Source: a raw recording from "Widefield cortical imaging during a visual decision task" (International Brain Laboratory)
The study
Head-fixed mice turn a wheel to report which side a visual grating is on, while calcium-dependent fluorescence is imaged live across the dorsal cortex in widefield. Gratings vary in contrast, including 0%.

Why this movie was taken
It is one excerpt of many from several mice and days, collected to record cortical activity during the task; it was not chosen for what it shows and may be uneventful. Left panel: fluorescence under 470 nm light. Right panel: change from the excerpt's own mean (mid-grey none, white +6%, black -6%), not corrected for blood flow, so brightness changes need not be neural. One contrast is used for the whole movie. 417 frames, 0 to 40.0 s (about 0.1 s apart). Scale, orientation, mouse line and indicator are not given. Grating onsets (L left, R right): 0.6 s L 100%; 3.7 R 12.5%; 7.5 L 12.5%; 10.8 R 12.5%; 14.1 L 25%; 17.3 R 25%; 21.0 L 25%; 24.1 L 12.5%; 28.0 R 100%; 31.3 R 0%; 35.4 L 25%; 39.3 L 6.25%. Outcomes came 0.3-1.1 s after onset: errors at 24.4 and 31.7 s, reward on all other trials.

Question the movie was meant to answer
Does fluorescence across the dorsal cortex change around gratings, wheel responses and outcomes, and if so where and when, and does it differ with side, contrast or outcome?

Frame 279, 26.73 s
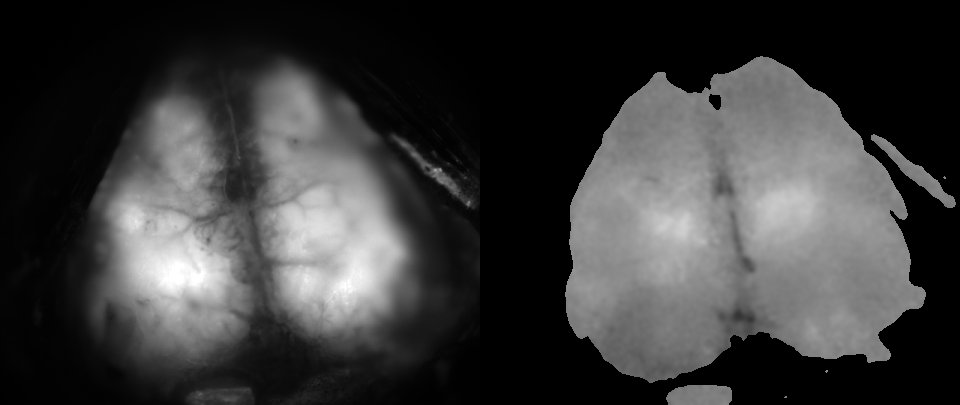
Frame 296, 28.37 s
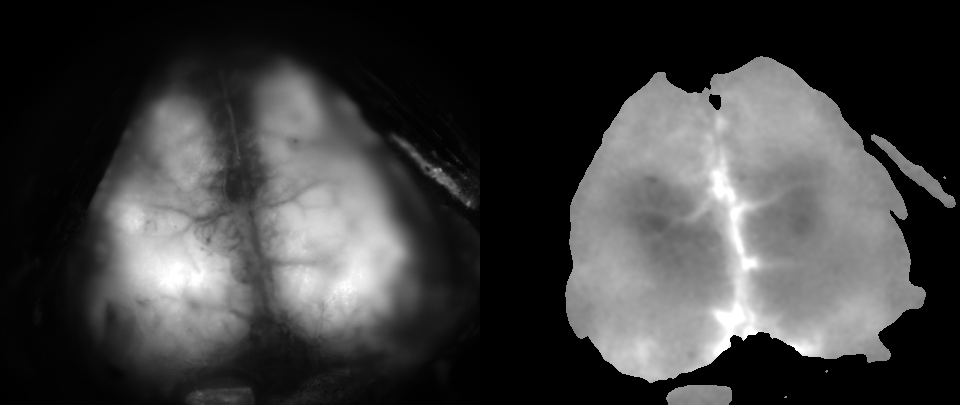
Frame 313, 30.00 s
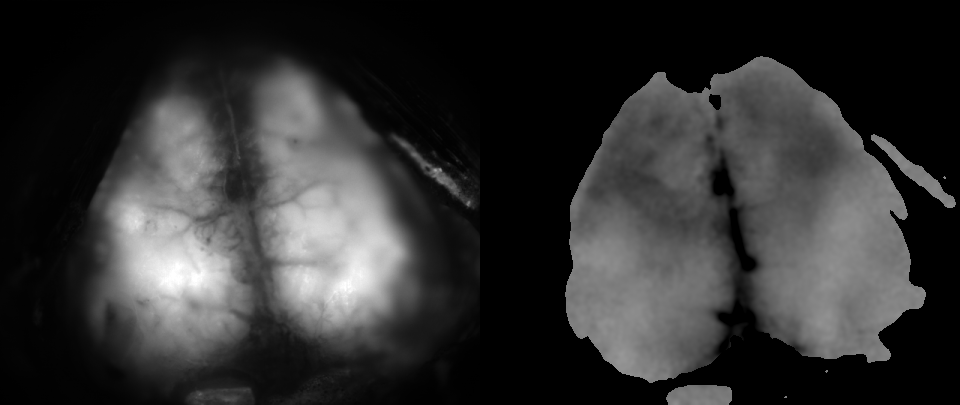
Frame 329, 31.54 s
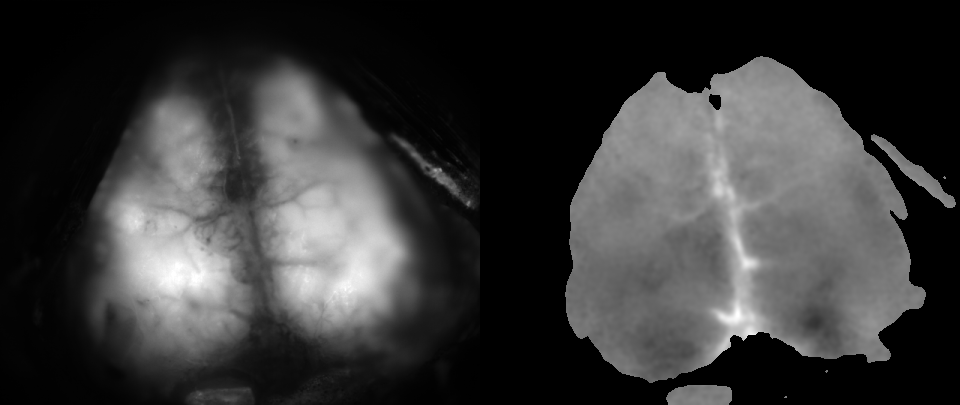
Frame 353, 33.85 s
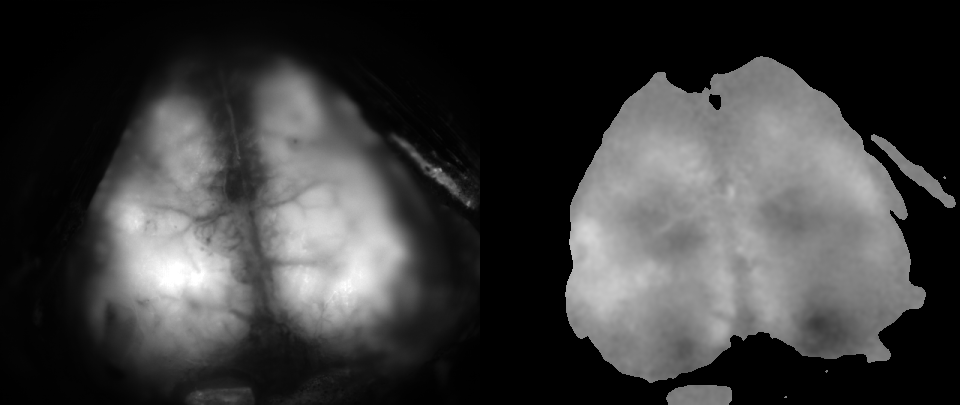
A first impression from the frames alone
Cortical events appear after both errors at about the time the next grating would have come after a reward. From the listed times, where the outcome time is known, the next grating usually follows a reward by about 2.6-2.9 s (1.0 to 3.7, 4.8 to 7.5, 7.9 to 10.8, 14.6 to 17.3, 21.5 to 24.1, 28.5 to 31.3). After the errors at 24.4 and 31.7 s the wait is longer (3.6 and 3.7 s). Near the usual delay, without a grating, medial patches activate at 26.73-27.02 s and a weak posterolateral focus is visible at 27.40 s. After the second error visual cortex brightens from 34.4 s, 2.7 s after the outcome. A learned expectation of the next grating is one explanation. Movement that itself delays the next trial, arousal or chance are others. The post-reward gap of 3.4 s before 39.3 s shows no comparable event near 38.6 s, the two error trials involve different areas, and posterior cortex also brightens at 22.8 s, only 1.3 s after a reward. The case is therefore weak but testable.

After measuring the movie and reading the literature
Visual cortex dims and rebrightens after some errors
In one mouse, the back of the cortex brightened before the next picture on 5 of 8 wrong choices, usually after first dimming; because every error has the same fixed pause, these movies cannot show that the mouse was expecting the picture.

The first reader saw cortical activity after both errors near the time the next grating would have followed a reward, and suggested expectation. The deciding tests, a varied timeout and blood, wheel and pupil correction, cannot be run on these movies, so the cause remains untested.

The two events differ. After the first error, medial patches start about 2.0 s later and peak at 2.4 s, with a whole-field flash, a sinus transient and a small image shift, as after nearly every reward. The later right focus is weak. After the second error the posterior cortex brightens on both sides, starting near 1.7 s and steepest near 2.6 s. The unprocessed panel shows the same rise of about 4.7%; image shift could produce at most 0.5%.

The longer wait is probably built in: published IBL methods give 1 s after reward and a 2 s timeout after error, and the movies show that difference.

In mouse FD_24 the posterior rise exceeds 1 z after 5 of 8 errors, including 4 of 6 in two further movies. With equal windows it is larger than after rewards (p 0.001-0.005), and it survives removal of the cortex-wide mean. It is not established in three movies from two other mice (11 errors, p 0.21). Choosing this mouse came after seeing the data.

Is it expectation? The timing in FD_24 is compatible: steepest at 2.2-3.1 s in 6 of 8 errors, around a usual gap of 2.6-2.7 s. Yet the pooled signal is lowest near 1.8 s and climbs from there, and there is no ramp before gratings after FD_24 rewards. Late gratings after reward bring no rise in 11 trials, but only two are from FD_24, and one of those rose. Grating removal alone fails because three of the five clear rises followed 0% contrast.

I favour recovery from a post-error change in arousal, stillness or blood flow, at about 60%. Evidence against my reading: one clear rise came without a deep dip, one deep dip recovered mostly earlier, and comparable rebounds away from errors and gratings are few. Blood flow is open: a broad lagged model removes the effect, though it includes cortical signal; a simple shift-and-sinus model leaves four of five rises.

The nearest paper opened explains similar ramps in passive visual cortex as relaxation, not prediction; another finds ramps without time-locking, while one preprint does report an omission-timed response. What is left as new is a post-error version in one mouse.

Verdict: one event is real and repeats within the mouse; the other is movement-like and earlier than claimed. Expectation is neither shown nor excluded.

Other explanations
1) Learned expectation of the grating (about 12%). For: FD_24 rises are steepest at 2.2-3.1 s in 6 of 8 errors, near its median reward gap of 2.6-2.7 s, and exceed those after rewards. Against: the main-movie rise starts at 1.7 s; no pre-grating ramp after FD_24 rewards (-0.14 z, SEM 0.14, 9 of 22 positive); rewards with gaps of 3.05 s or more do not rise (mean -0.18 z, 4 of 11 positive; errors v these p 0.018). That last test hardly bears on FD_24: only 2 of 11 are from it, one falling (-0.58) and one rising (+0.44). Every error has the same timeout, so the clocks cannot be separated. 
2) Timeout end or screen change at 2.0 s (about 15%). For: it precedes most of the steep rises and the medial onset. Against: 3 of the 5 clear FD_24 rises followed 0% contrast, with no visible grating to remove; no posterior step across the other movies (-0.02 z, p 0.89). Another state cue is not excluded. 
3) Purely technical or vascular cause (about 10%). Image shift is excluded as the main cause: at most 0.8% where the clear rises are 1.4-4.7%. Blood flow is not excluded. Removing shift and sinus without lags leaves 0.85-1.8 z in four of the five, but only 0.17 z in other2 33.9 s. A model with 24 lagged regressors including medial cortex removes the effect (other-movie residual -0.10 z, p 0.67), but over-corrects. 
4) Chance (about 3%): unlikely for all FD_24 repeats, but the mouse was singled out after seeing maps.

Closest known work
Nearest: PMC13496207 (opened in part): two-photon imaging of visual/parietal cortex in passive mice; stimulus-inhibited cells ramp up between stimuli and through an unexpected omission, explained as relaxation, not prediction. Same: rise near the time of an absent stimulus. Differs: single cells, passive, no errors. Left as new: only a post-error version in uncorrected widefield, in one mouse. 
PMC12094227 (opened): visual neurons ramp through omitted images without locking to expected onset; spikes. PMC10849505 (opened): points the other way, elevated V1 response peaking when a trained element was omitted. PMC7673548 (opened): task-entrained, arousal-linked human visual cortex BOLD without visual drive; it cites monkey anticipatory blood signals. PMC5883328 (opened): arousal depolarises then hyperpolarises V1. PMC8186564 (opened): temporal expectation modulates motor cortex in mesoscale imaging. PMC8324299 (opened): movement activity across dorsal cortex in a wheel task. PMC8137147, PMC12408349, PMC12408363 (opened): task timing.

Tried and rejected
Both main-movie events at 2.6-2.9 s: rejected, the medial one peaks at 2.4 s. Pre-grating ramp after FD_24 rewards: rejected, 9 of 22 positive. Grating removal as sole cause: rejected by three 0% trials. Image shift: rejected by the raw panel and gradient estimate. Lagged regression as proof of artefact: not accepted, over-corrects. The trough-to-grating comparison (3.55 v 0.93 z) used unequal windows and was replaced by equal windows. An earlier example of a rebound without a grating (other4 35.4 s) was withdrawn: a grating came 1.0 s later. Caveats: windows were chosen from the main movie and FD_24 after pooled maps, so p values are optimistic; trials in a movie are not independent. Subtracting the excerpt mean cannot create a trial rise; excerpting limits the count to 8 errors in this mouse.

